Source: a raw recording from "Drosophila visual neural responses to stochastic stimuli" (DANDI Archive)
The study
The authors image neurons of the motion-detection circuit in the optic lobe of living Drosophila by two-photon microscopy during visual stimulation. They manipulate single cell types to ask how the timing of excitatory and inhibitory inputs sets the speed tuning of the direction-selective cells T4 (light edges) and T5 (dark edges). T4 is excited by Mi1 and Tm3 and inhibited by Mi4 and CT1.

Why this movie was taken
It is one recording of many across genotypes, not chosen for its content. This female fly has Mi4 output blocked by tetanus toxin (T4T5_GC6f_Mi4_TNT); T4 and T5 express GCaMP6f (brighter when calcium rises; 930 nm excitation). Left: fluorescence, fixed contrast, gamma 0.9. Right: dF/F against each pixel's 25th percentile in the clip, -35.5% (black) to +567.2% (white). The clip covers 0 to 59.69 s, 195 frames, each averaging 4 raw frames (stated 13 Hz, so about 0.31 s per frame); it is only the first 780 of 12762 raw frames. Stimulus identity and times are not stored; scale unknown. Stripes or uniform flicker are probably stray stimulus light. Stored frames appear motion-corrected (black margins, jumps possible); two raw frames were moved back. Orientation is uncertain, and no structures are labelled.

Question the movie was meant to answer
When and where, if at all, does calcium change in T4 and T5 neurons during visual stimulation with Mi4 output blocked?

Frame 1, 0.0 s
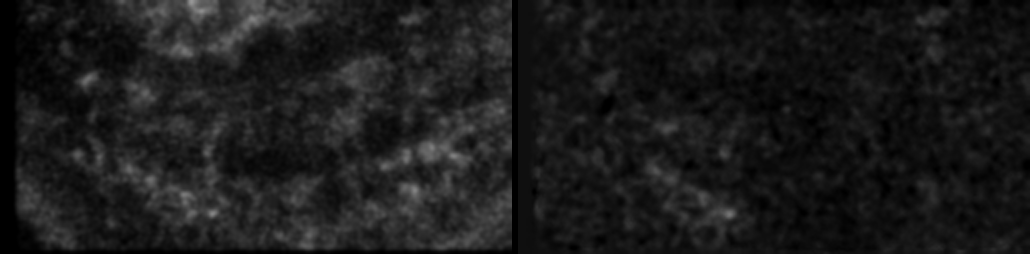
T4 and T5 are the first direction-selective neurons of the fly's motion pathway. From other work, T4 dendrites lie in the innermost medulla and T5 dendrites in the first lobula layer, and both send axons to four lobula plate layers, one for each direction of motion. A T4 cell compares signals from neighbouring points in space: Mi1 and Tm3 bring fast excitation, while Mi4 and CT1 bring inhibition that normally cuts the response short or cancels it for motion the wrong way. Here tetanus toxin cleaves synaptobrevin in Mi4, stopping its vesicle release, so T4 should lose part of that inhibition. T5 gets no major direct Mi4 input, which would make it a useful comparison if the two could be told apart here.

At the start, GCaMP6f marks T4/T5 neurites in a strongly labelled patch at one edge and a curved, patchy band across the field, with poorly labelled gaps between. Resting brightness mixes neurite density, expression and calcium, so it is not activity by itself. Most of the tissue is near baseline, but one stretch of the band is modestly raised, with a small hotspot, suggesting weak local calcium activity. Whether a stimulus caused it is unknown, and the layers cannot be assigned.

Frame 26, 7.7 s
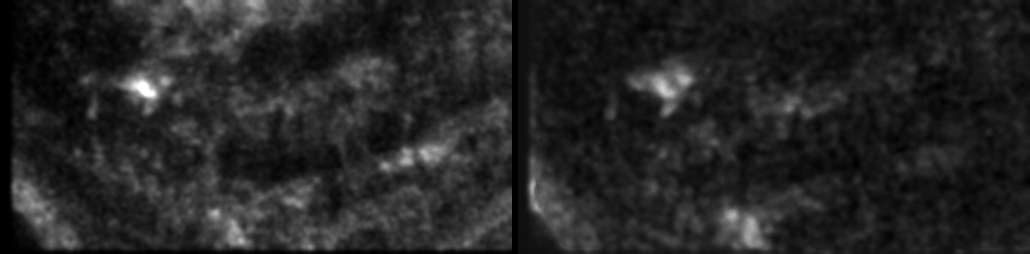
Small groups of T4/T5 neurites now take up calcium at separate places, while most of the labelled tissue stays near baseline. The weak activity in the curved band at the start had gone by 1.2 s, so it was a brief transient. Faint, short-lived spots follow elsewhere. From about 5 s, activity appears in one clump of the middle neuropil, then nearer the centre by 5.5 to 6.5 s, and by 7.7 s most strongly in a compact clump on the opposite side. A second focus rises in the lower band from 6.5 s, and the lower corner strip brightens too, though its extreme edge is unreliable after motion correction.

Because neighbouring columns view neighbouring points in space, this order could reflect a stimulus crossing the retinotopic map, with T4/T5 cells depolarising and opening voltage-gated calcium channels in turn. Stimulus times are missing, but other flies in this dataset, including ones with Mi4 intact, also become active from about 8 s into their recordings. A shared visual stimulus is therefore more likely than spontaneous activity. It also means that activity at this moment does not depend on silencing Mi4.

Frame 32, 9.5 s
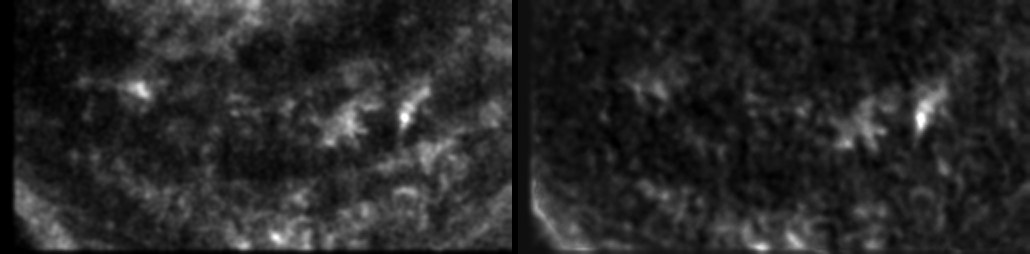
T4/T5 activity now switches sides: one group of neurites shuts down as another takes up calcium across the middle neuropil. The compact clump active at 7.7 s peaks at 8.3 s and stays strong to about 8.9 s. A neighbouring clump joins it, rising from 8.0 s and peaking at 8.6 to 8.9 s, while activity in the lower band also spreads and peaks. By 9.5 s these have largely faded, leaving small spots in the lower band. Two clumps at the far side appear at 8.6 s; the inner one is strongest near 9.2 s, and the outer, elongated one is still rising at 9.5 s.

The stretch between the sides shows only a brief, weak response near 8.0 s, before its neighbours peak, so the shift toward the far side is stepwise rather than a continuous wave. A feature that drives only the columns tuned to its direction would leave such a gap; separate stimulus features could too. Decay within about a second suggests calcium entry stops and clearance takes over, although GCaMP6f also slows the visible fall. Local responses in a Mi4-intact control fly also last about a second, so this brevity shows no obvious effect of the block.

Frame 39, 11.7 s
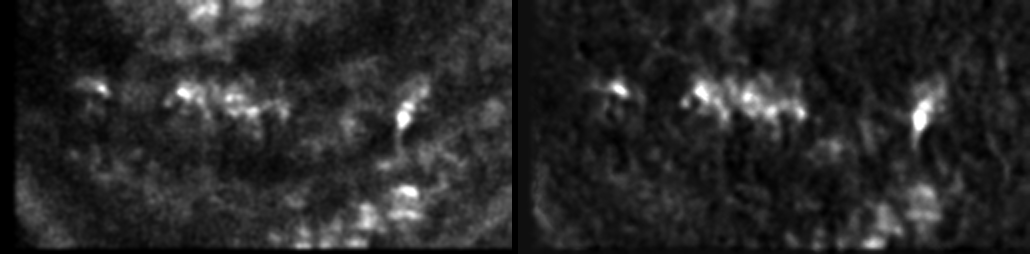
T4/T5 activity now passes into the middle stretch that had stayed nearly silent, so those neurites can respond and were simply not driven strongly before. The inner far-side clump recovers to a second peak at 10.2 s, then fades as calcium rises near the centre at 11.1 s. The response strengthens and extends away from that clump at 11.4 s, and by 11.7 s it fills a row of small clumps, with a separate focus beyond. This stepwise order revives the idea of a feature crossing the retinotopic map, at least locally, but differing response delays could also produce it.

The lower band behaves differently: one end responds at 11.1 s, activity shifts inward at 11.4 s and is gone by 11.7 s, while the other end builds up. The outer far-side clump stays active throughout, dipping near 11.1 s and rebounding. GCaMP6f decay alone is too fast for that, so calcium entry probably continues or repeats. Weakened inhibition could prolong it, but this movie cannot test that.

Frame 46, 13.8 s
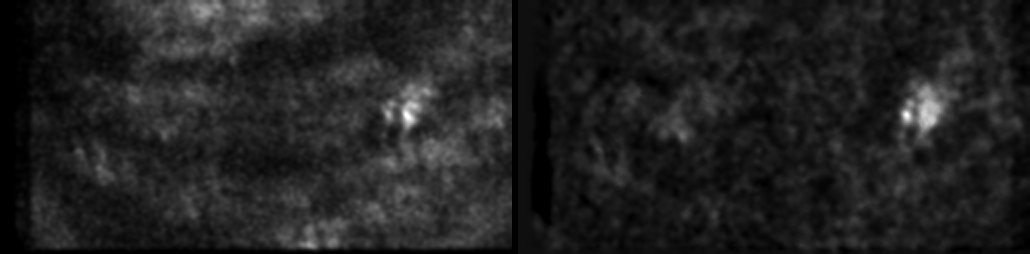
Most of the T4/T5 neurites that were active at 11.7 s now return to rest, while the outer far-side clump keeps responding. The middle row and the focus beyond it dim by 12.0 s and are largely quiet by 12.3 s, so their calcium entry was brief. The outer clump stays strong and even brightens around 13.2 to 13.5 s. Since all these cells carry the same GCaMP6f, slow indicator decay cannot explain this difference; sustained or repeated drive probably does. Lost Mi4 inhibition would not obviously single out one clump, as the toxin should affect Mi4 across the map.

In the lower band, activity steps along: the segments near its base fade as a paired clump peaks at 12.0 to 12.3 s. A neighbour further out flares at 12.3 s, and the pair then declines. A weak spot joined to a thin neurite lingers beside the former row. At 13.8 s the tissue probably shifts or defocuses, so the outer clump's new granular shape is not reliable evidence of new neurites responding.

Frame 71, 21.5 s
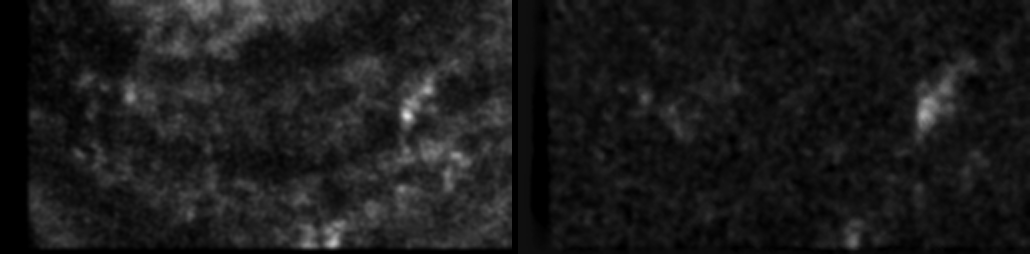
The outer far-side T4/T5 neurites stop and restart rather than staying on, while most of the labelled population rests. Their calcium drops steeply by 15.1 s and is nearly at baseline at 15.7 to 16.0 s. It returns at 16.3 to 16.6 s, stays moderately raised, and flares strongly at 19.4 to 19.7 s. After a dip near 20.9 s it is stronger again by 21.5 s and extends along an elongated process, so either more of the same cells' arbor or neighbouring cells are now active. The extra granules of 13.8 s do not persist, consistent with a tissue shift then.

On the other side, calcium rises in a winding neurite and a cluster of small branches from 15.4 s, peaks in the neurite at 16.9 s, weakens by 17.8 s and is nearly gone by 19.1 s. Such transients fit short synaptic drive. A small spot in the lower band appears at 18.5 s and lingers faintly.

The repeated far-side responses at one place probably reflect repeated calcium entry during this period, not one unbroken discharge. Recurring local input, intrinsic excitability or weakened inhibition could each produce them. A focus at the lower edge at 21.5 s is less certain because motion could affect it.

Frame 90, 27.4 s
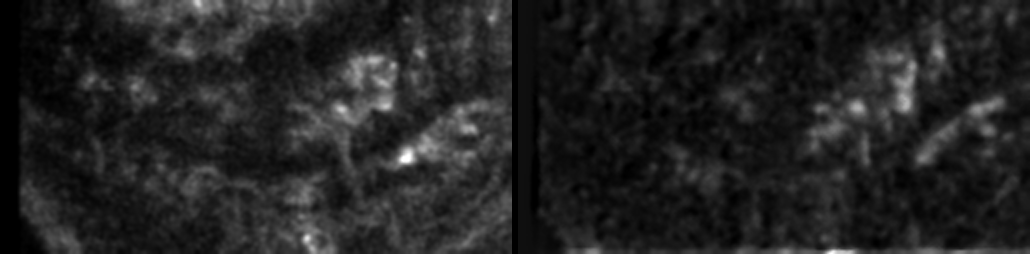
The outer far-side T4/T5 neurites finally fall quiet, and a new bout starts at the opposite side and works inward. Far-side calcium drops through 22.5 s and is almost gone by 23.4 s, so the drive was prolonged but not permanent. Meanwhile a small focus at the outer end of the opposite side rises from 21.8 s and flares very strongly at 23.1 s. At 23.7 s a stretch of the lower band lights up, and by 24.3 s so do a cluster nearer the centre and a clump toward the far side. The opposite cluster is strongest at 25.2 to 25.5 s and mostly quiet by 26.5 s, whereas the far-side activity resolves into bright, branching neurites and continues.

The onsets step from the opposite side toward the far side, as a feature crossing the retinotopic map would make them, but the groups overlap and end at different times, so several inputs probably contribute. These are not the cells that led the bout at 8 s. Other flies, with and without Mi4 output, also become active near 24 s, which favours a shared stimulus, perhaps a different kind of edge.

By 27.4 s a ring-like clump, thin neurites and an elongated process stand out. Fine neurites also appear where dF/F barely rises, so the tissue has probably shifted in depth, and part of this new pattern may be different arbors entering the plane rather than fresh calcium entry.

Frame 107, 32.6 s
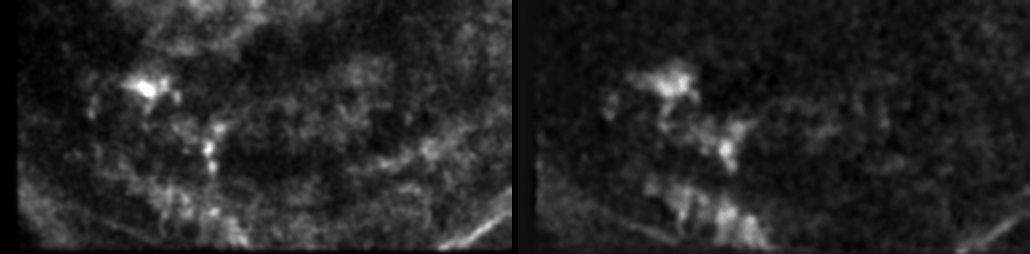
T4/T5 activity runs down to a near-silent pause, then restarts on the opposite side. The elongated process peaks at 27.7 s and fades, while the far-side branching neurites strengthen to a peak near 28.3 s. Their calcium then declines and is almost gone by 30.8 s. The clump and its thin neurite stay in view through most of this decline, so calcium really fell there; the depth shift I raised at 27.4 s cannot explain it all. A decline over about two seconds outlasts GCaMP6f's own decay, so the drive probably tapered off.

Only weak foci appear at 31.7 s, mainly at the far edge. The restart begins at 32.0 s in a small neurite at the outer end of the opposite side. By 32.6 s calcium has risen strongly in a compact clump, a branched neurite nearer the centre and a stretch of the lower band. These are the same places that lit together at 8.3 to 8.9 s, about 24 s earlier. Such a close repeat fits one stimulus shown again, driving the same columns, much better than spontaneous activity. The far-side corner strand, which brightens gradually from about 28.5 s, is probably shifted tissue, not activity.

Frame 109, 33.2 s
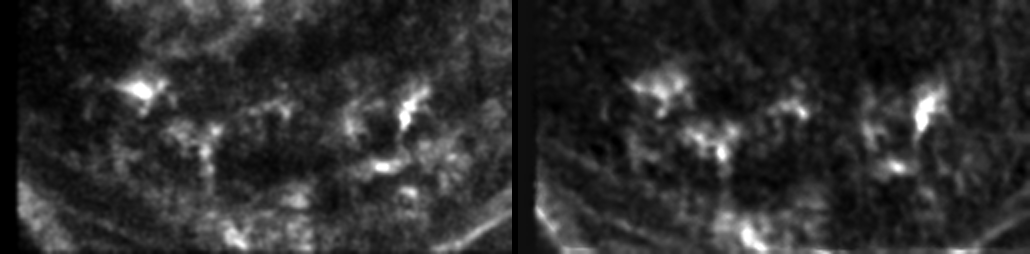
T4/T5 activity now spreads from one side to groups across the neuropil, so the restart at 32.6 s was only its first part. Two far-side foci, near baseline at 32.6 s, take up calcium at 32.9 s. By 33.2 s the elongated one has risen steeply; it lies where the outer far-side neurites responded repeatedly from 8.6 to 23 s, so they have been called back after about ten silent seconds. The other focus has strengthened, and weaker activity appears in a clump beside them and in a small branch near the centre. Meanwhile the opposite compact clump stays active and the branched neurite peaks at 32.9 s, then weakens. In the lower band, the outer stretch fades while an inner focus strengthens.

The central branch responds after the far side has begun, so one feature sweeping steadily across the map fits poorly. Yet opposite side first, far side next is the order of 8 to 10 s, now run in under a second instead of nearly two. A repeated stimulus, perhaps faster this time, reaching cells with different delays or preferred directions is likely. Finer detail and brighter edge strands at 33.2 s suggest a small tissue shift, which may exaggerate the weaker new foci, but the two far-side rises began before it.

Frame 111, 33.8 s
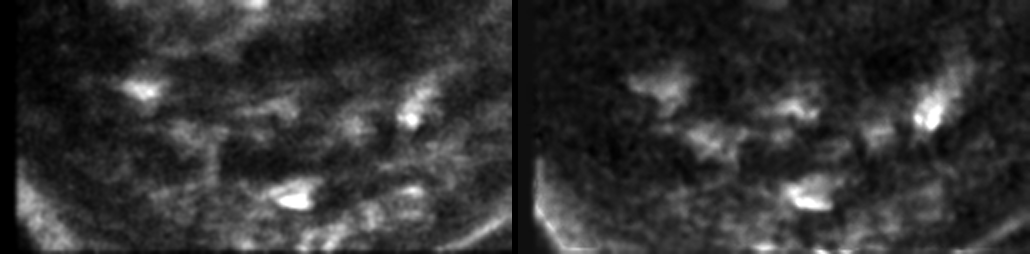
T4/T5 activity in the lower band moves on again: the focus that was strong at 33.2 s declines as its neighbour toward the far side takes up calcium. That neighbour is only weakly raised at 33.2 s, clearer at 33.5 s and strong by 33.8 s. Following the earlier fade of the outer stretch, this gives three steps in one direction, as a feature crossing the retinotopic map would produce locally, though graded delays could too.

Elsewhere the groups diverge. The smaller far-side focus is mostly gone by 33.8 s, a brief response, while the elongated one stays strong past a peak near 33.5 s. The central branch and the clump beside the far-side foci stay active, and the opposite groups weaken. Such mixed durations again suggest separate drives.

At 33.8 s the tissue smears, probably from motion or a depth change, so small losses are uncertain. The lower-band rise began before the smear, but its final size may be exaggerated.

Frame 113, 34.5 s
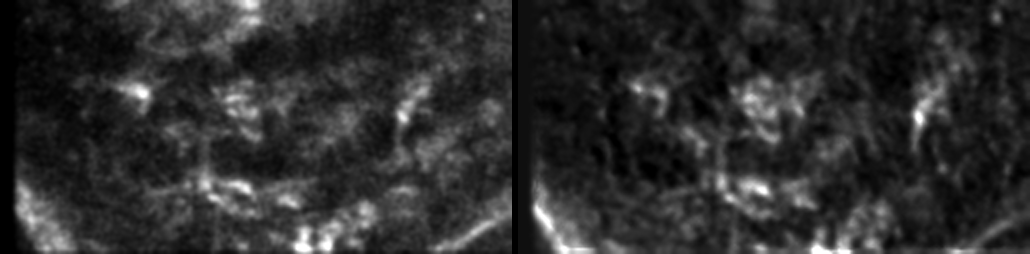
T4/T5 activity reaches its widest extent so far at 34.2 s, covering about a fifth of the imaged area, and then moves back the other way, toward the opposite side, in both the lower band and the centre. In the lower band, the focus that rose at 33.8 s is still strong at 34.2 s, when its neighbour on the opposite side also shows high calcium. By 34.5 s the first has dropped steeply while the neighbour stays high. In the centre, the small branch becomes a wider cluster at 34.2 s. Its far-side end then dims, leaving mainly the opposite-side branches.

The tissue refocuses between 33.8 and 34.2 s, so the apparent onsets may partly be arbors returning to the plane. The later declines are firmer, because thin neurites stay in view. The far-side elongated process weakens too.

This reversal qualifies the one-direction sequence I read at 33.8 s, since the smear may have hidden the neighbour. A passage outward followed by a return would also fit. Matching shifts in two places suggest shared retinotopic drive, though staggered decay could mimic them.

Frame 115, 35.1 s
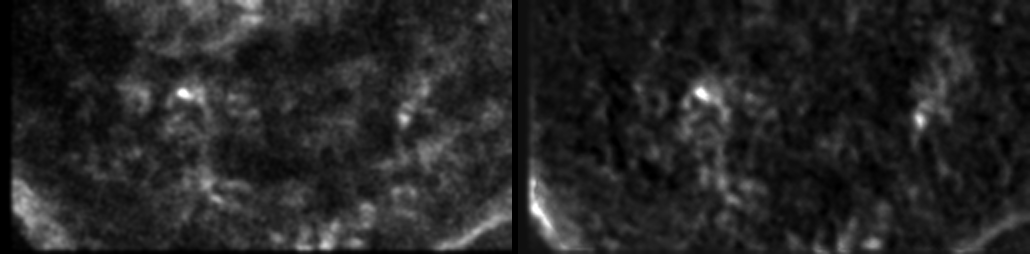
T4/T5 activity takes another step toward the opposite side, which strengthens the 34.5 s reading of a local shift across the map. The wide central cluster shrinks to a compact core by 34.8 s and is nearly quiet at 35.1 s. By then, calcium has risen sharply in a small focus with an arching neurite, in the gap between that cluster and the opposite clump. In the lower band, the outermost focus drops first, the forked branches nearer the base stay strong at 34.8 s, and then they dim too.

The new focus appears within one frame, fitting fast depolarisation and calcium entry. It lies at the end of the row of clumps that filled in the same direction at 11.1 to 11.7 s, after the far side had responded. The return passage has therefore recurred, as repeated visual drive would make it, though differing delays remain possible. The thin neurite running to the lower band stays in view, so a tissue shift probably cannot explain the whole exchange, though it may sharpen it. The far-side focus levels off after its fall, and the already active opposite clump fades, so no single sweep covers the whole field.

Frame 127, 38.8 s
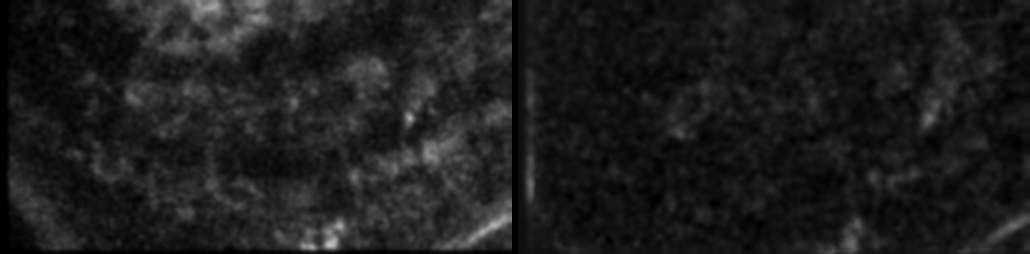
T4/T5 activity takes one more step toward the opposite side, then runs down to near rest. At 35.4 s the small focus and its arching neurite are joined by a broad, granular cluster that lies beside the compact clump, not in it, and reaches into the outer lower band. By 36.3 s calcium has dropped across most of this group, leaving a hooked neurite at its outer end and a small focus above it. This extends the local sequence I described at 34.5 and 35.1 s, as if a feature had crossed those columns and moved on, though staggered delays still fit. The compact clump, strong when activity set out from this side, barely responds on the return, as cells preferring one direction of motion would behave; that is a guess.

The hooked neurite fades gradually and is almost gone by 38.2 s. That outlasts GCaMP6f's own decay, so its drive probably tapered. The far-side focus weakens at 36.3 s and partly recovers by 37.5 s, so it seems separately driven. Small central and far-side rises near 37.5 to 38.2 s stay weak.

The lower corner strip on the opposite side dims to its resting level by 36.9 s, while the far-side corner strand stays bright, so shifted tissue has not fully returned and some of the early drop may be a depth change.

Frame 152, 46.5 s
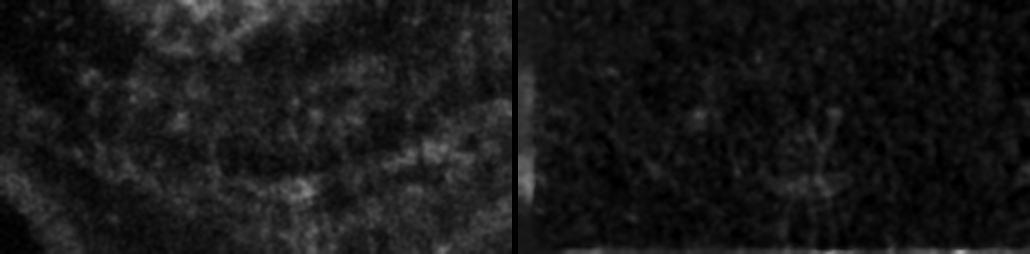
T4/T5 activity stays sparse, with a few neurites taking turns while most of the population rests, and then stops. The outer far-side neurites strengthen to 39.1 to 39.7 s, at 40.0 s together with a thin process running toward the lower band. This fits calcium rising in connected parts of one arbor, but overlapping cells could look the same. They weaken by 41.2 s, linger faintly, brighten briefly at 44.6 s and are at rest by 45.5 s.

Across the field, the winding neurite seen at 16.9 s switches on again with a thin side branch between 40.0 and 41.2 s. It peaks at 42.2 and 43.1 s, is weaker at 44.0 s and is gone by 45.2 s. GCaMP6f decay alone would not hold it that long, so drive probably continued or repeated. A compact focus nearer the centre appears at 42.8 s, peaks at 44.3 s, outlasts it, then fades by 46.5 s. These overlapping but unequal responses suggest separate inputs rather than a single sweep.

By 46.2 s almost nothing is active, the quietest moment since the start. At 46.5 s, the faint branching neurites in the centre coincide with changed tissue borders, so they are probably shifted arbors rather than new activity.

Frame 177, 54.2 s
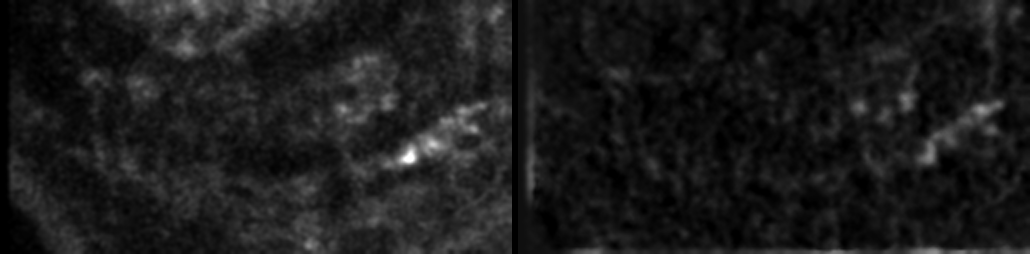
T4/T5 activity restarts after the sparse stretch, first in the centre and then toward the opposite side, before far-side neurites take over. Central branches rise at 47.1 s; by 47.4 to 47.7 s calcium is high in a beaded cluster between them and the compact clump, which itself stays near baseline, and small foci appear toward the far side. By 48.3 s activity reaches small spots further out on the opposite side. Most of this has faded to a diffuse residue by 48.9 s, fitting brief synaptic drive.

The far side responds from 49.5 s: calcium rises in an elongated process and a bouton-like swelling beside it, then at 49.8 to 50.2 s in a focus near the ring-like clump. The group is strongest at 51.4 to 52.0 s, with extra branches and the ring-like clump itself. By 52.9 s the clump and most side branches have dropped, but the process stays raised through 54.2 s, which is too long for GCaMP6f decay alone and suggests continued or repeated calcium entry. Its strongest point moves from the outer part to the inner end, probably uneven drive along one arbor or overlapping cells.

The process follows a band already visible at 46.5 s, so a tissue shift alone probably cannot explain its rise, though some side branches may have entered the plane. The ring-like clump and this band also responded together at 27 to 28 s, so the same cells are probably driven again.

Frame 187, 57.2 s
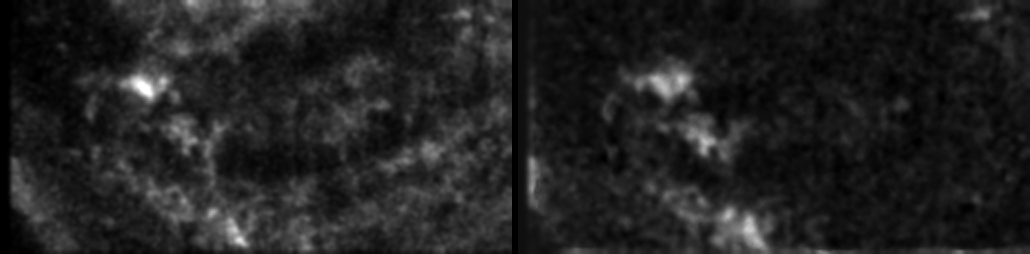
T4/T5 activity changes sides again: the far-side process falls quiet while groups on the opposite side and in the lower band take up calcium. The process dips from 54.5 to 55.4 s and brightens again at its inner end at 55.7 to 56.0 s. Two bouton-like swellings below the ring-like clump, in view since 53.8 s, dim only partly in between, so a depth shift explains little of that dip. By 56.6 s the process has dropped close to rest, and its band is still visible at 57.2 s, so this decline is firmer.

On the opposite side, a small outer neurite rises from 55.7 s and peaks at 56.6 s. By 57.2 s it has dimmed, while the neighbouring compact clump and another cluster nearer the centre are strong. This order runs toward the centre, the reverse of 34.5 to 35.7 s, but it repeats 32.0 to 32.9 s almost place for place, about 24.5 s later, and the pattern of 8.3 to 8.9 s as well. The same stimulus reaching the same columns again is the likeliest cause. The lower band is less orderly: its outer stretch peaks at 56.6 s, between two rises of an inner focus near the unreliable lower edge.

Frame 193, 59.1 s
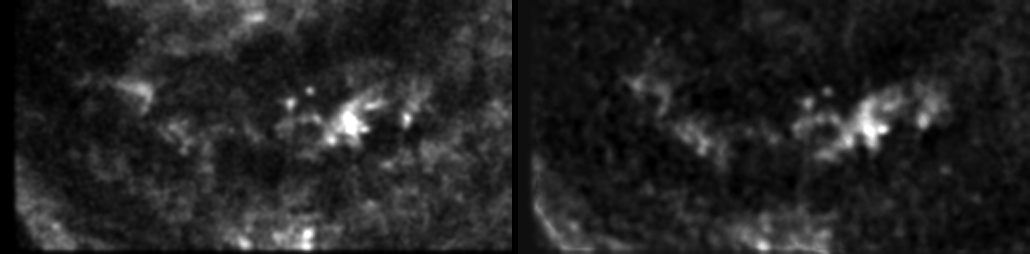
T4/T5 activity now passes across the centre to the far side, extending the order I saw at 57.2 s and strengthening the idea of a feature moving that way. The opposite clump declines gradually from 57.8 s, and the cluster nearer the centre, with a thin bridge leading inward, weakens more slowly. Beyond it, calcium rises faintly at 57.5 s in a branched far-side group. By 58.5 s this group includes a ring of small swellings on its inner side, and at 59.1 s its core jumps and a further focus outward strengthens.

The core builds over about 1.6 s, slower than GCaMP6f's own rise, so synaptic drive probably grew or recruited more neurites. It keeps its shape during the final jump, favouring real calcium entry, although a tissue shift near 57.8 s may have sharpened the fine detail. The lower band also shifts toward the far side, less reliably near its edge. The groups overlap in time, so staggered delays remain possible.

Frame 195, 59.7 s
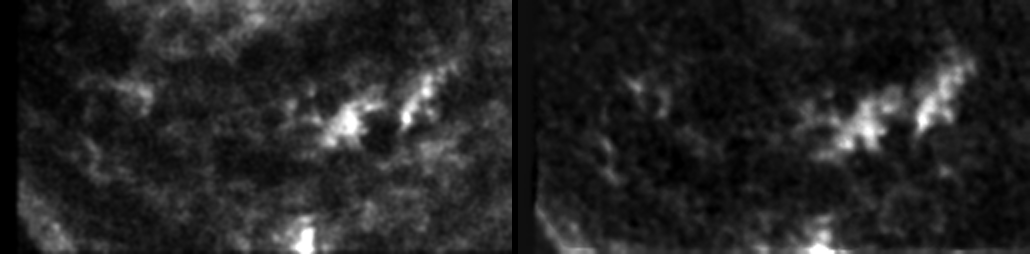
T4/T5 activity takes a further step outward on the far side, continuing the order seen since 57.2 s. The focus that was only strengthening at 59.1 s becomes a long, beaded process with a short side branch by 59.4 s, and stays strong at 59.7 s. It occupies the same place as the outer far-side neurites that rose at 8.6 to 9.8 s and at 33.2 s. The inner core beside it holds, then dims slightly. Behind it, the ring of swellings fades and the cluster nearer the centre is almost gone. The lower band also narrows to one bright focus toward the far side, though that lies at the unreliable edge.

Such a fast rise fits strong depolarisation and calcium entry along one arbor or several overlapping ones. This is the third passage from the opposite side to the far side, with the same places in much the same order, so a stimulus repeated about every 25 s probably drives it. A weak outer neurite on the opposite side at 59.7 s does not fit one sweep, unless it is shifted tissue.

The clip ends mid-response. With Mi4 blocked, T4/T5 calcium still rises locally and repeatedly, and flies with Mi4 intact are active at about the same times. Without stimulus identity and times, neither tuning nor Mi4's contribution can be judged.

